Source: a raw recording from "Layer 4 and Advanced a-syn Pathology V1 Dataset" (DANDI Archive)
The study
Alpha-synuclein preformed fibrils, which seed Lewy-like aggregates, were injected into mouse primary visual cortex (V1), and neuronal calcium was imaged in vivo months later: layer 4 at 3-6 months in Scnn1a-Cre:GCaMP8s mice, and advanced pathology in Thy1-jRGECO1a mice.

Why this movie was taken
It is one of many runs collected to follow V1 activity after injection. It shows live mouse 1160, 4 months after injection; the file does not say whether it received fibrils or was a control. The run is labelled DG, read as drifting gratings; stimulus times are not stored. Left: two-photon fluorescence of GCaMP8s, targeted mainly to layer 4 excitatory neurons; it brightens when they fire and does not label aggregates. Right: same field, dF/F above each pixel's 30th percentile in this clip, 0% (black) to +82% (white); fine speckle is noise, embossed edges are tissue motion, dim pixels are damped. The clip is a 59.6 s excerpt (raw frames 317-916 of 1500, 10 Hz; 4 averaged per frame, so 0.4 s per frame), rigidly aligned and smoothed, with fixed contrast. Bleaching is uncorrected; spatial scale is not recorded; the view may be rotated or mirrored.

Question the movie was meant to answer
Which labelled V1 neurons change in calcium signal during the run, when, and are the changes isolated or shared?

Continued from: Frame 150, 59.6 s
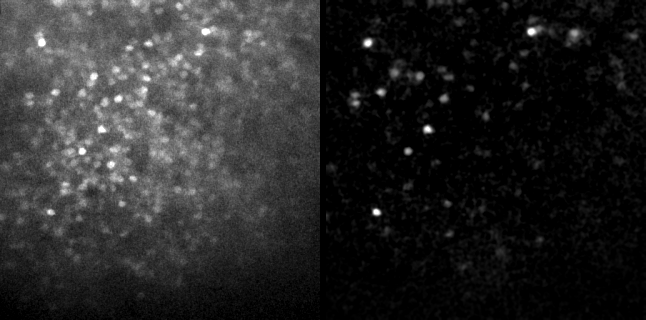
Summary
Layer 4 excitatory neurons relay thalamic visual input into V1, excite one another locally and pass activity mainly to layer 2/3. GCaMP8s reports their spiking as calcium rises that outlast the spikes. In this clip, activity stays sparse and keeps changing hands. Scattered cells active at 0.0 s partly give way to others by 0.8 s. Several separated cells switch on together at 5.6 s, and the active set is broadest near 6.8-7.2 s, at up to about 40 of 214 measurable somata. Separated upper cells rise at 10.4-11.6 s, new cells appear across the movement at 14.8-15.2 s, and a central soma stays strong at 19.2-21.2 s as an upper group joins. Small groups return at 27.2-28.0 s and 32.8-35.6 s, and another broad set appears at 38.8-40.0 s. The clip ends with a few strong, separated cells. No population-wide volley is visible, and fewer cells are active late than early, even after slow drift is removed. Brain movement, clearest at 14.8 s, temporarily hides cells. Field-wide falls of about 10-20%, as at 1.6, 15.6 and 50.0 s, are proportional to tissue brightness and leave somata sharp, so they are not added background light or simple defocus.

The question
The movie answers this partly. It shows well over a hundred labelled neurons changing at some time, mostly alone or in small groups while nearby cells stay quiet. Isolated or handed-over activity is clear at 36.4 s and in the central soma at 19.2-21.2 s. Changes are nevertheless shared more than independent firing would predict: the number of active cells fluctuates more than in time-shuffled traces, even after removal of slow drift and local surround signal. Shared rises are clearest at 5.6-7.2, 10.8-12.0, 15.2, 19.6-20.0 and 39.6-40.0 s, with a smaller one at 58.4-58.8 s; exact onset timing around 14.8-15.2 s is hidden by movement. The field-wide signal also rises and falls about every 4 s. Without stimulus times or treatment, the clip cannot assign these events to gratings or reveal an alpha-synuclein effect.

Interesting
1. Field fluorescence cycles at about 4.0 s, with peaks close to multiples of 4 s and troughs about 2 s later. The same period appears in five of six runs examined, in four mice; four of those runs have nearly the same timing relative to recording start, while the run from mouse 1302 shows no clear cycle. A grating cycle driving neuropil is a likely explanation, since gratings strongly modulate neuropil in layer 2/3 of mouse V1 (PMC5519560); equipment-timed gain is possible. Confidence: high for the rhythm, moderate to low for cause. Test: stimulus log, blank-screen run and a calcium-independent fluorophore.

2. Some cells recur together, as at about 8-9 and 40 s. Much of the apparent overlap between 0.0 and 11.6 s reflects slow decline across the clip, and the remaining matches are only modestly above chance. Confidence: low. Test: tuning maps and alignment to repeated stimuli.

3. Adjacent cells sometimes exchange activity, as in the edge pair (4.0-7.2 s) and upper trio (34.8-36.4 s), but over the whole clip close neighbours are not more anticorrelated than distant cells. Different tuning or latency suffices; local inhibition is not needed. Confidence: moderate. Test: tuning maps, then single-cell photostimulation.

4. Some neurons stay raised for seconds, including the edge cell until about 4 s and the central soma at 19.2-21.2 s, while most bouts last about a second. Repeated spiking is probable; altered calcium clearance is possible. Confidence: moderate. Test: simultaneous electrophysiology, with fibril and control comparison.

